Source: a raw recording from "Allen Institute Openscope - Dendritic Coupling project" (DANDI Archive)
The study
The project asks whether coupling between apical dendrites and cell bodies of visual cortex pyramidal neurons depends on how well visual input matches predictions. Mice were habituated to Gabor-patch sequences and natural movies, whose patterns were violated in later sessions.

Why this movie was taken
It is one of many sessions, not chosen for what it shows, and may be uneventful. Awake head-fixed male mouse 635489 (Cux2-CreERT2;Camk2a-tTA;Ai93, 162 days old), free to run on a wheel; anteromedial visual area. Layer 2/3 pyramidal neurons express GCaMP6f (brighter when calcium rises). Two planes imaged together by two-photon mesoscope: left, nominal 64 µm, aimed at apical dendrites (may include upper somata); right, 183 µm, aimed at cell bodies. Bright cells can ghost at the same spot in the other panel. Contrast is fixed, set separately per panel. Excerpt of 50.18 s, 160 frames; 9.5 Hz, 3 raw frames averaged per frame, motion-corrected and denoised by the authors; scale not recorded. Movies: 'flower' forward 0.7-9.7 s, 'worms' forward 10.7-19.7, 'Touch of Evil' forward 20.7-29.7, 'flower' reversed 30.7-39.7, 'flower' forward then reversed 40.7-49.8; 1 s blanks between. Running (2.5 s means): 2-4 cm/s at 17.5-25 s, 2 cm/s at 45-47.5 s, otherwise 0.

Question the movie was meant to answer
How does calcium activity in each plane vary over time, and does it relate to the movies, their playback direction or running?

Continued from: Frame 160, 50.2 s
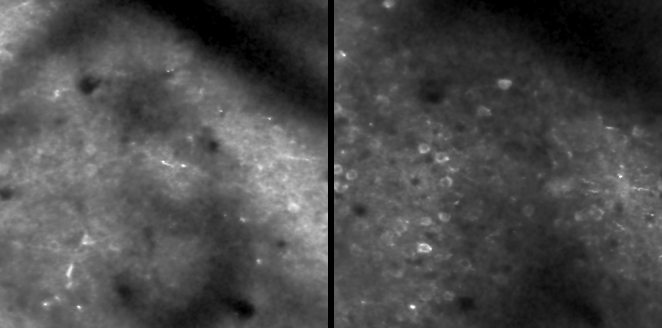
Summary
Layer 2/3 pyramidal neurons spike, calcium enters their somata and can spread into dendrites with back-propagating spikes, and GCaMP6f reports it. Here, activity was sparse and passed between small, changing sets of cells, while most somata stayed dim rings. A radiating deeper arbor burst at 13.6-14.5 s and 22.4-23.4 s; both times its dendrites dimmed while its probable soma stayed bright, and the same shallow segments lit with them. Two edge cells brightened together at 16.4 s, and an upper soma and a deeper one at 17.7-18.0 s. An upper neuron lit its soma and branches at 22.1-22.4 s and 46.1-46.4 s, with weaker rises at 31.9 and 36.3 s. A filled soma near the shadow fired weakly at 4.7, 15.2 and 47.7 s and strongly at 32.5 and 36.3 s, with widespread dendrites only in the last of these. Shallow tuft-like dendrites stayed bright at 48.0-48.9 s. At 50.2 s, the arbor's dendrites and shallow segments brightened again with little somatic rise.

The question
Partly answered. Both planes show brief, staggered calcium events. In the arbor, dendrites lost half their signal in about 0.5-0.6 s and the soma in about 1 s, the soma's time being partly stretched by saturation. Shallow activity is not purely dendritic, because upper somata appear, and some shallow patches are probably ghosts. More events began per second during running (about 1.7-3 against 0.9-1.2 when still), and quiet background in both planes was 3% brighter on the display. With only two running bouts this is at the edge of chance, and a burst-rich stretch at 13-15 s came while still. Running does not gate single cells: the arbor burst both still and running, and the upper neuron fired weakly while still. Elsewhere, running on average lowers activity in this area during visual stimulation (PMC8967903). Event rate did not differ between reversed playback and the rest, but each movie was shown once or twice, so direction and content remain unresolved.

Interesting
1. Several shallow dendrite segments rose and fell with the deeper arbor in both bursts, almost perfectly correlated with its dendrites (r about 0.95 for the brightest), and rose again at 50.2 s. They are probably that neuron's apical branches. Another horizontal shallow dendrite, bright near 12 and 18 s, was unrelated (r about 0). Confidence is moderate to good: the signal is too large for a ghost, but no connection is visible. A z-stack with sparse labelling would test this.

2. At 50.2 s the arbor's dendrites brightened while the soma barely did. The first frames of both earlier bursts looked alike, so this is probably a burst starting, cut off by the excerpt's end. The small spot beside the soma also flashed alone at 33.5 and 45.1 s, so it is probably a different cell. Confidence is moderate. Later frames and faster imaging would help.

3. The filled soma lit many dendrites only in its strongest burst, at 36.6 s. Two shallow structures without deep matches brightened faintly with its 32.5 s event and strongly at 36.6 s. Dendritic spread may therefore grade with burst strength, although state-dependent inhibition of dendrites is possible. Confidence is low to moderate, as weak dendritic signals could be missed. Unsaturated traces, then paired electrophysiology or interneuron silencing, would test it.

